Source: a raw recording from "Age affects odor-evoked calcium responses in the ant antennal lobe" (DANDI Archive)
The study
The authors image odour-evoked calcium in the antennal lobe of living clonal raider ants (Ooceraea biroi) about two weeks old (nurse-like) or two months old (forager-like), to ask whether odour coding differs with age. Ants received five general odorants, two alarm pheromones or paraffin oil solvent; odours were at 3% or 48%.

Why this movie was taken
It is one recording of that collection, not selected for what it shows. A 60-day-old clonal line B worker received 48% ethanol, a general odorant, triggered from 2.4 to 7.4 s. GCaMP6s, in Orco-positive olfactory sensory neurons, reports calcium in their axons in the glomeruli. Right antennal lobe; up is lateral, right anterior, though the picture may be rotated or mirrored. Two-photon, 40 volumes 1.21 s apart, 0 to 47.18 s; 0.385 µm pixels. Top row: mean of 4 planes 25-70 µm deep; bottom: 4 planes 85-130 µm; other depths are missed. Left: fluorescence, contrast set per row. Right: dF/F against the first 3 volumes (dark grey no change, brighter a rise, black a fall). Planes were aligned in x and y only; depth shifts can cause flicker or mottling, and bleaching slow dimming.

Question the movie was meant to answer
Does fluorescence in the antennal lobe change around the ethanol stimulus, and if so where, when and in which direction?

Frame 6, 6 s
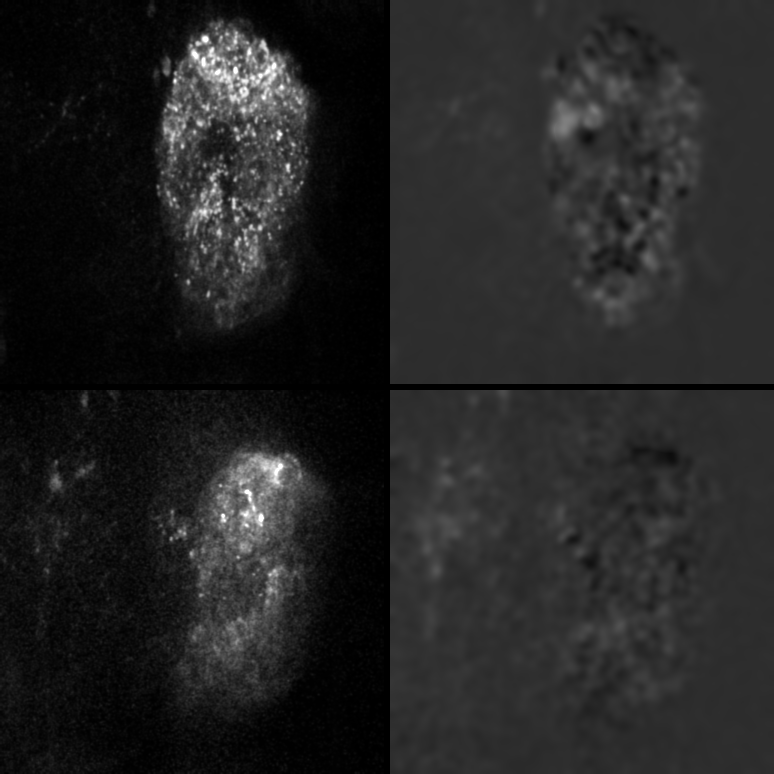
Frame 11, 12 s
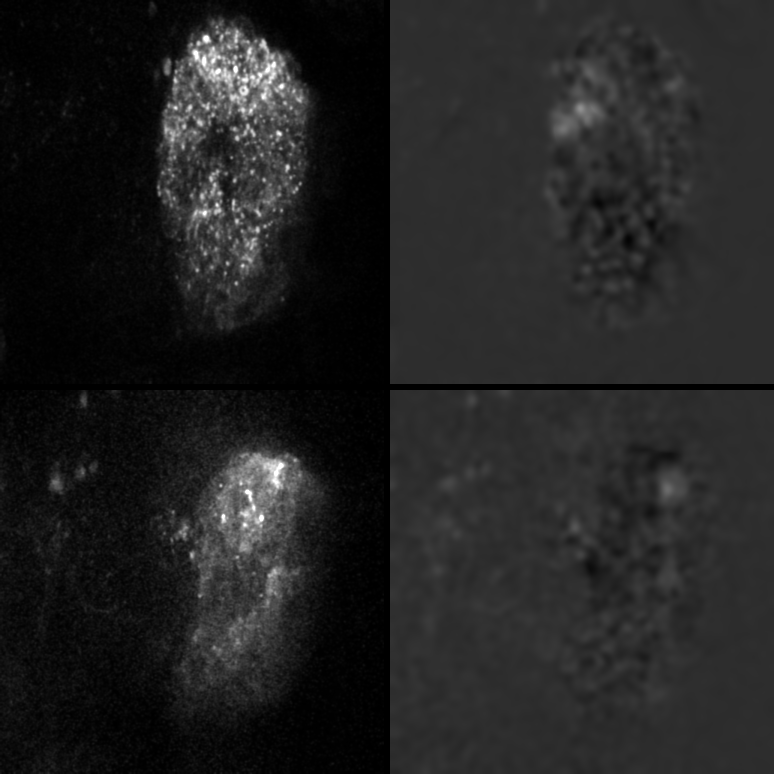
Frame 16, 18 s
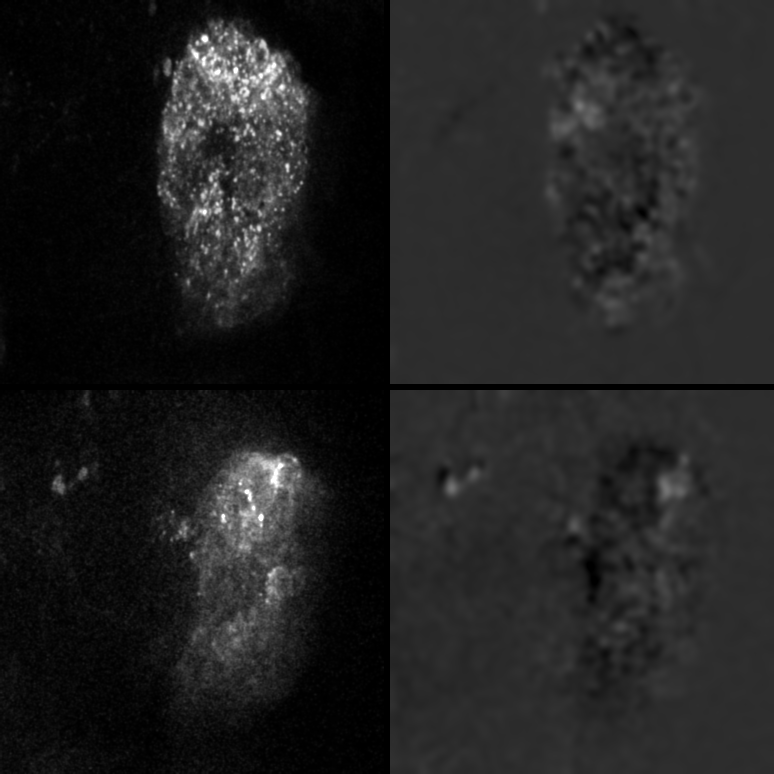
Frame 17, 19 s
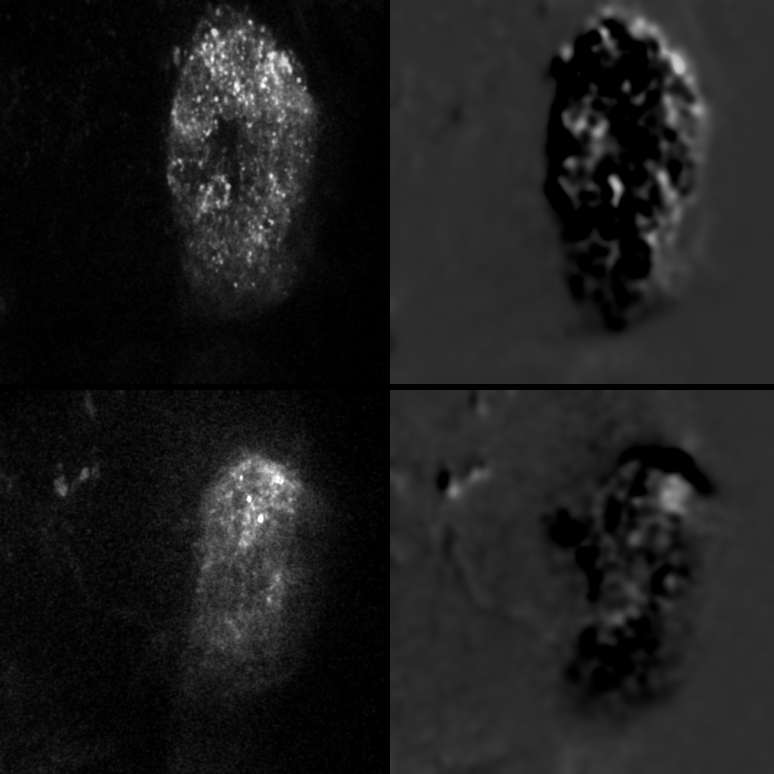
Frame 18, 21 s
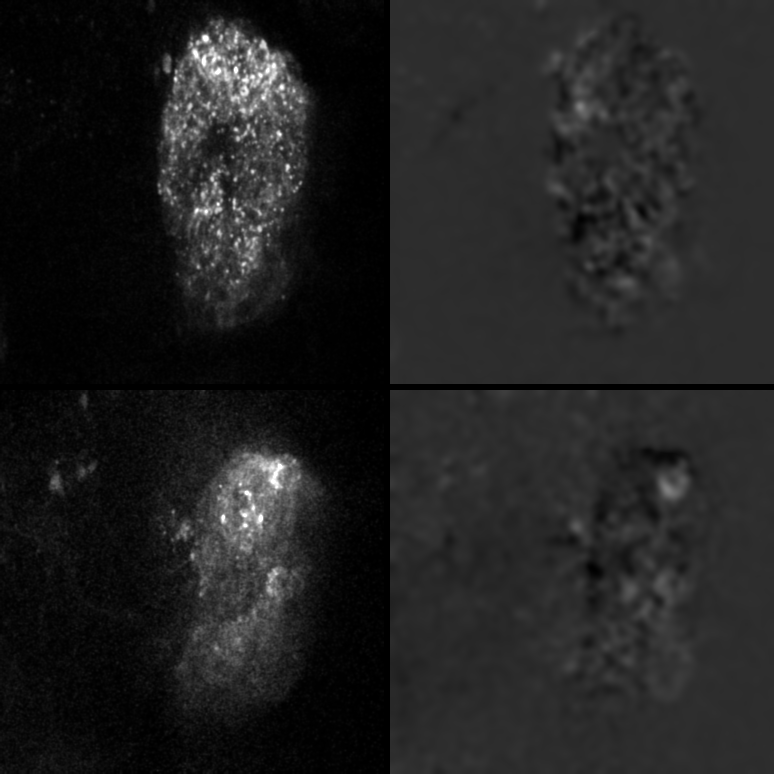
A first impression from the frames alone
One small territory of sensory axons takes up calcium during ethanol, while most of the imaged lobe shows no clear response. Seen: a compact dF/F patch appears at 5 s, during the stimulus. It strengthens to 8-10 s as two parts that merge, stays in place through changing mottle, and is still faintly visible at 21 s. Nothing comparable appears elsewhere in the superficial lobe. Inference: a high ethanol dose drives one or a few adjoining glomeruli. The two parts could be two neighbouring receptor channels or two lobes of one glomerulus. Gaps in depth limit any claim of sparseness.

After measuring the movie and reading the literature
Ethanol lights up one small antennal-lobe spot
When one old clonal raider ant smelled ethanol, sensory nerve endings in one small area of its first smell centre showed a calcium rise, and the same place lit up in both of the two ethanol trials examined in that ant.

Limits first. Everything here comes from one ant. No solvent trial could be opened, single planes and glomerular outlines were not available, and 0 of 2 other old ants given the same ethanol dose clearly show the patch.

In this ant the patch is real. At the posterior-lateral edge of the superficial antennal lobe, fluorescence is flat for four volumes, rises by 29% at frame 5 (4.8 s), peaks near 55% at frames 8-9 and falls to about 20% by frames 14-15. The residue at 21 s is marginal. The mean rise over frames 6-10 is 0.44; the highest of 1,090 circles elsewhere is 0.24. The brain jumps in depth from frame 17 on, but while the patch forms the rest of the lobe keeps its structure.

A second ethanol trial is the independent test: the same spot rises by 0.35 with the same time course, 2 of 2 trials in all. The peaks lie 2.8 um apart, and the maps agree (0.58) better than any shifted comparison (0.41). The margin there is smaller (next position 0.32), and depth shifts alone can lift this spot by 0.18-0.28. When depth motion is regressed out, 0.43 and 0.35-0.37 remain, still above every other position. A 3-hexanone trial gives no rise there (0 of 1) although the lobe responds strongly. This argues against valve or airflow, though the depth match is imperfect.

The indicator is in sensory axons, so calcium entering axon terminals is the natural reading. One or a few glomeruli is inferred from size, 22 x 11 um. Averaging four planes could merge neighbours and alters amplitude; receptor, mechanism and ethanol specificity are untested. The slower side arm sits among bright puncta and cannot be called a second channel.

'One territory' should read 'one dominant territory in the planes shown'. A weaker blob about 18 um away rises in both trials, the repeat has a posterior-edge rise, and 25 of 33 planes are missing. Outside the patch the two trials' maps agree no better than chance. Dim tissue outside the lobe also brightens, unexplained but far too weak to make the patch.

The nearest paper, PMC11265976, already analyses these recordings and counts ethanol-responding regions. In its time window the patch averages 0.165 over these two trials, below its 0.2 criterion, though its projection differs. Its supplementary maps could not be viewed. Localised, repeatable odour responses are also known in Camponotus. What remains is one ant's ethanol spot: sound but ordinary.

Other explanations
1) Depth motion, or averaging of 4 planes with x-y alignment only: about 5%. For: shifts can lift the patch by 0.18-0.28 in the repeat (frames 3 and 25), and in the young-ant ethylpyrazine movie, visibly unstable, one circle reaches 0.334, so a bright spot in a single movie is not proof. Against: lobe structure is stable while the patch forms, the rise survives motion regression in both trials and the time course is smooth. Averaging can merge glomeruli at different depths and change size and amplitude; it cannot easily give a repeated stimulus-timed rise. 2) Response to solvent, airflow or valve: about 10%. For: not testable with the supplied movies. Against: 3-hexanone, with the same trigger, gives no patch, and the paper says each ant's paraffin-oil baseline was checked as constant. That the 3-hexanone movie lies at a slightly different depth weakens this. 3) Two neighbouring receptor channels rather than one glomerulus: undecided. 4) A wider response whose other parts are missed: likely in some degree. A weaker lateral blob, a posterior-edge rise in the repeat (0.74 at frame 6) and 25 absent planes mean that sparseness is not established. 5) Diffuse background brightening: dim tissue left of the lobe rises (main 0.63, repeat 0.96, 3-hexanone 0.34), but by only 9-15 raw units against 341 and 243 in the patch in the two ethanol trials, so it cannot make the patch. Its source is unknown.

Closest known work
PMC11265976 (opened, passages): nearest. Same dataset, odour, dose, age group and indicator, with ethanol-responding ROIs counted; what is left is only the place and time course of one ethanol patch in one ant. PMC2841603 (opened, passages): Camponotus fellah; reproducible, mostly excitatory localised patterns to aliphatic alcohols, aldehydes and ketones; differs in species, neuron class (projection neurons), dye and odours. PMC10334690 (Hart et al. 2023, Cell): tried, not in the open collection; PMC11265976 says its odorant panel evoked robust responses there, so it may hold a closer ethanol map, unread. PMC13733831 (opened, abstract only): O. biroi OSN GCaMP6s in pupae, spontaneous activity, not odour responses.

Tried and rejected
Other ants: after rough registration (correlation 0.51 and 0.61) rec_16046077 gives 0.125 at the patch position, with 18% of positions as high, and rec_16048981 gives 0.014 (viewed). In their own frames their largest circles are 0.301 and 0.106, in the lateral part of the lobe but not matched to the patch. These are too poorly matched to call homologous or truly absent. Map agreement outside the patch zone is 0.29, within the shifted-map null, and deep-plane maps of the two trials correlate at only 0.17, so no wider repeating ethanol pattern is shown. Late bright spots in the repeat (the central one from frame 11) were set aside because they persist without decay amid lobe-wide mottling. My first expectation that the patch would meet the paper's 0.2 criterion was rejected by a check. The extra-lobe brightening was not pursued.

